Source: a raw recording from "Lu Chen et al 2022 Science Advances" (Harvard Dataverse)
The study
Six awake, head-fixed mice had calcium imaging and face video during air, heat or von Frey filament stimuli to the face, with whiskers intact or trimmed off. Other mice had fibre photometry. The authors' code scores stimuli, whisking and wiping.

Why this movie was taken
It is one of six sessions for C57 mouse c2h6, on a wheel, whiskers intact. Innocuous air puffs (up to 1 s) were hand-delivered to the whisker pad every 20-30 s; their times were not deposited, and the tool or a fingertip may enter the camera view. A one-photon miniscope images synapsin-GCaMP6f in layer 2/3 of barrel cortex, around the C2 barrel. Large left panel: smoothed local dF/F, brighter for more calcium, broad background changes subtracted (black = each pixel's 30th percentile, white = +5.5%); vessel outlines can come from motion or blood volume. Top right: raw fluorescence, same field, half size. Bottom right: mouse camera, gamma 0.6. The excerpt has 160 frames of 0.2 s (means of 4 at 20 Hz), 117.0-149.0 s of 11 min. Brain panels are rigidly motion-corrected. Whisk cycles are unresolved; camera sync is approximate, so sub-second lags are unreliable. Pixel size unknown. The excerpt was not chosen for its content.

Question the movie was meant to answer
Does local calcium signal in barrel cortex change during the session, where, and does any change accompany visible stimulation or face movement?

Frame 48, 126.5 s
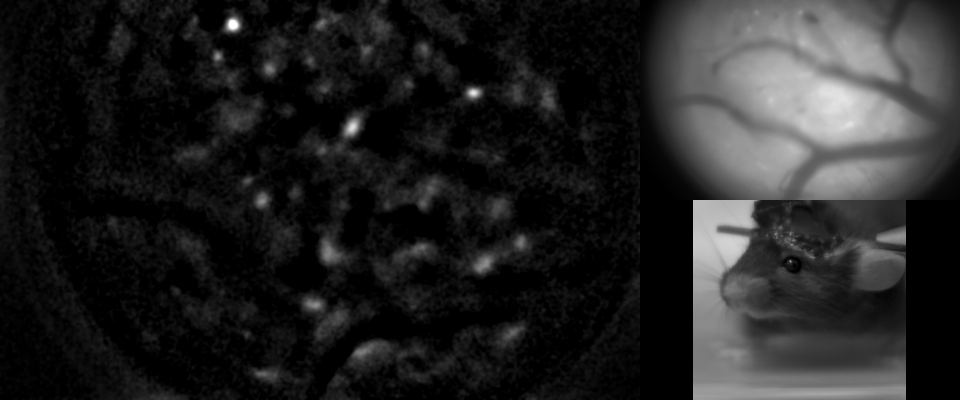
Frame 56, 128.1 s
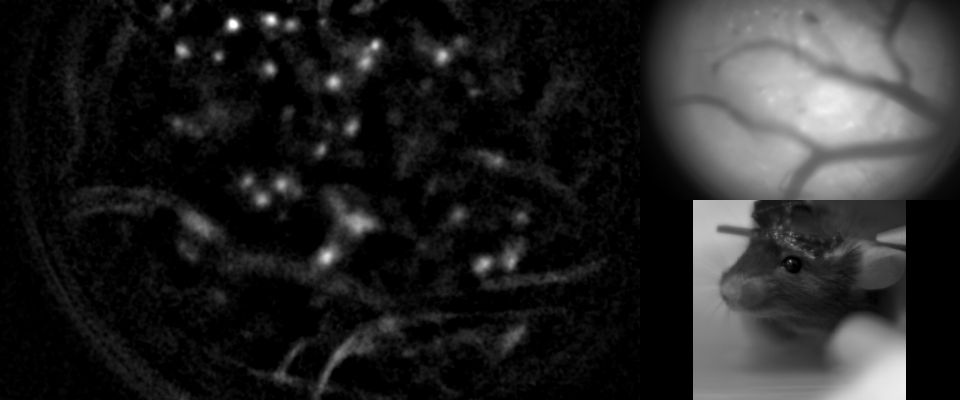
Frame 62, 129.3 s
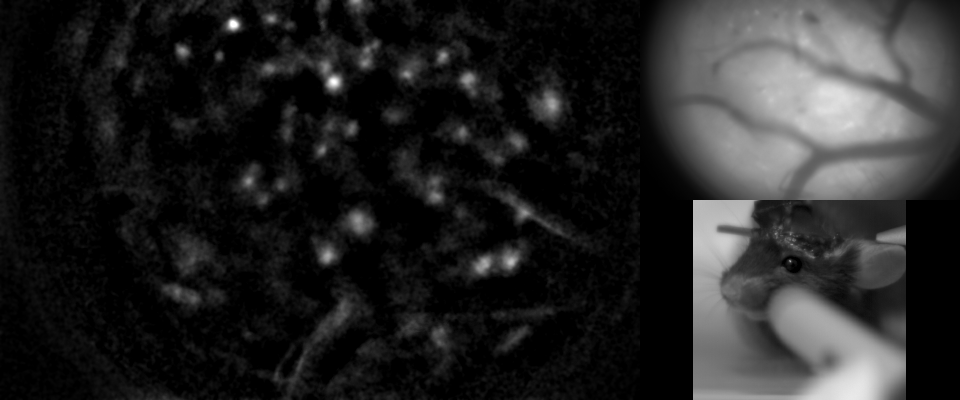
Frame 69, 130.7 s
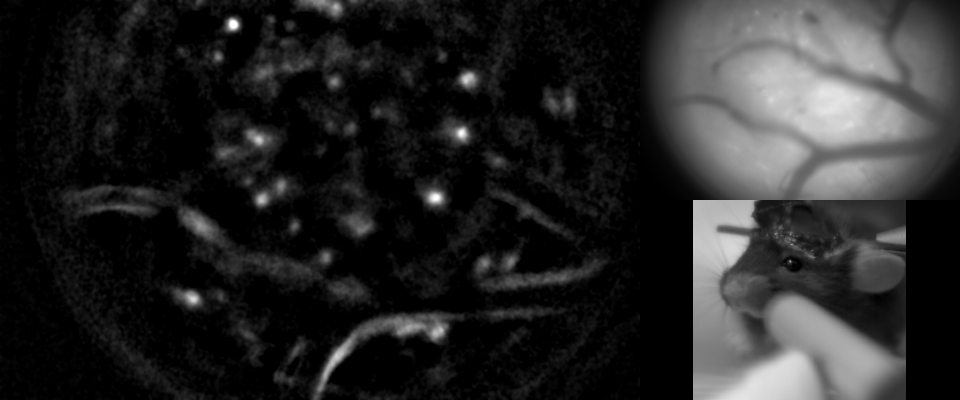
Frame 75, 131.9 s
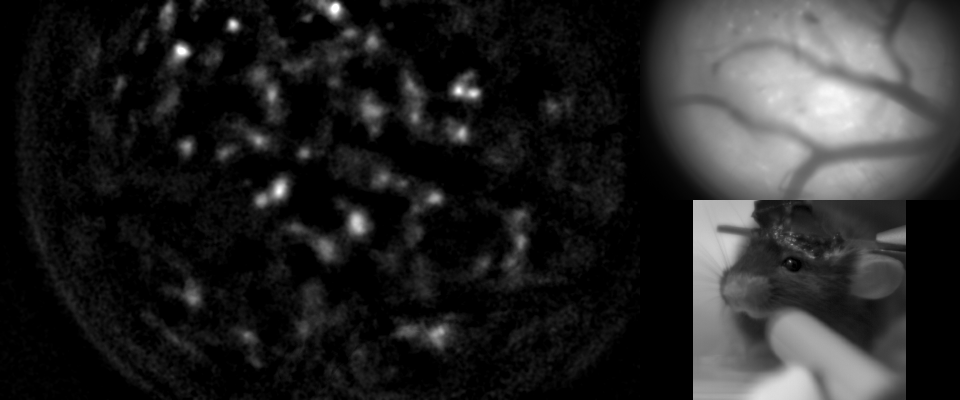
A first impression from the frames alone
Active sources accumulate over about 15 s, then partly drain, on a slower time scale than any approach or calcium transient. Seen: about 15-20 lit sources up to 127 s, about 27 at 127.5-131 s, 40-45 by 133-138 s and about 30 by 148 s, while individual cells turn over within seconds. Established: locomotion, whisking and arousal can raise layer 2/3 activity. Inference: a slow state variable, such as arousal built up by repeated handling or sustained running, sets how many cells take part, and faster turnover decides which ones. Slow focal drift is the main rival, because the lower vessel's profile also changes across the excerpt.

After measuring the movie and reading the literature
Lit touch-cortex spots double, cause unknown
In one 32-second clip from one mouse, the number of lit spots in touch cortex rose from about 13 to about 33, in two jumps rather than a smooth build-up, but only 3 of 13 visible events around the face were followed by a rise, so what caused it is not known.

The cause could not be established, and the main test of it came out against a simple answer. Of 13 visible events near the face, 3 were followed by a clear rise in lit sources, no better than chance (p=0.72). Puff times, whisker contact, wheel speed and pupil were unavailable, and the full 11 min was not in hand.

What is seen is the rise itself. At 161 fixed positions in one clip, about 13 sources were lit until 126 s, 20-25 from 127 to 131 s, about 33 around 133-136 s and 25 at the end. Free blob counts agree. The swing exceeds that of independently shifted cells (p=0.002) and is present in raw local contrast. Cells turn over: episodes last 1.2 s at the median and active sets overlap by at most a third.

Could processing have made it? The panel subtracts background, clips at each pixel's 30th percentile, averages four frames and covers 32 s of 11 min. The raw panel and fixed masks argue against the display as sole cause, and control positions show no plateau. Averaging cannot create a change lasting many seconds. Excerpting matters: 32 s cannot distinguish a recurrent rise from a rare one, and it sets the baseline. Sharpness does not follow the count here, but does in 5 of 5 other movies (r=0.58-0.86), so optical contributions are not fully excluded.

The reader's slow ramp is not the best description. Two steps, near 127.3 and 131.9 s, fit better in 9 of 9 settings, an advantage seen in 0.7% of simulated ramps. Step times alone prove little: simulated ramps put them there in 19%.

The steps coincide with a tool entering view (127.5 s) and an eye closure (131.2 s). Both tool entries were followed by rises, but three of four eye closures or narrowings were followed by falls, and the count dropped while the hand returned at 144-149 s. Onsets were also frequent at 142-144 s without a lasting rise. Handling and engagement remain plausible; a slow state is not excluded.

A comparable slow swing exceeded chance in 3 of 5 other movies, following motion well only in c2h3. Sustained layer 2/3 activity during running and touch is published (PMC6565743); another study found arousal hyperpolarising barrel cortex (PMC5883328). The source paper was not found, and its record does not report this. The claim kept is narrow: one clip, one mouse, a real rise of a known kind, cause untested.

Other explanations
1. Slow internal state (the reader's account). For: plateau and decline, weak event locking (3 of 13). Against: two steps fit better than a ramp (0.7% of ramp simulations); no measure of state; one movie. About 0.25.
2. Focus, motion or vessel-related contrast. For: count follows normalised sharpness in 5 of 5 other movies (r=0.58-0.86, although active cells themselves raise this measure), source patterns decorrelate with time (0.49 to -0.25), drift terms alone R2=0.37. Against: r=-0.01 in this movie; spot width and control positions show no plateau; transients rise faster than they decay. Axial motion was not measured. About 0.15.
3. Blood volume, neuropil or background subtraction. For: raw brightness follows the count (r=0.72). Against: brightness is back near 131-133 around 144 s while the count is about 25-31. About 0.1.
4. Chance clustering of independent transients: circular shift p=0.002, one excerpt. About 0.05.

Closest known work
PMC6565743 (opened, passages), the nearest: two-photon L2/3 and L5 barrel cortex in running mice with wall touch. Same: about a third of L2/3 neurons rise at running onset, lasting seconds; L2/3 responses to touch are sustained, running or resting. Differs: controlled wall, measured whisking and speed. Left as new: only the count of lit sources with turnover during hand-held handling in one clip, without a shown cause.
PMC5883328 (opened, passages): voltage imaging; locomotion/arousal hyperpolarised barrel cortex and reduced puff responses, so it goes against assuming arousal raises activity.
PMC9250522 (opened for a few words only; abstract): odours alter barrel cortex activity partly via whisking.
PMC4764557, PMC8660016 (abstracts only): barrel cortex during whisker-guided locomotion; arousal and movement in thalamus.

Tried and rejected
General event locking: 3 of 13, p=0.72, so my first reading, two event-driven recruitments, is withdrawn. Smooth ramp and single step: worse fits. Light from the bright hand: raw brightness is low at 144.2 s. Camera motion as predictor: contaminated by the hand. Sources split by early activity: circular. Change at the motion-derived times 121.4 and 141.6 s, 3 s before to 2-5 s after: in the main movie 12.6 to 12.8 and 29.4 to 26.7; rises of over 2 in 6 of 10 cases in the five others; these times are inferred, not deposited.

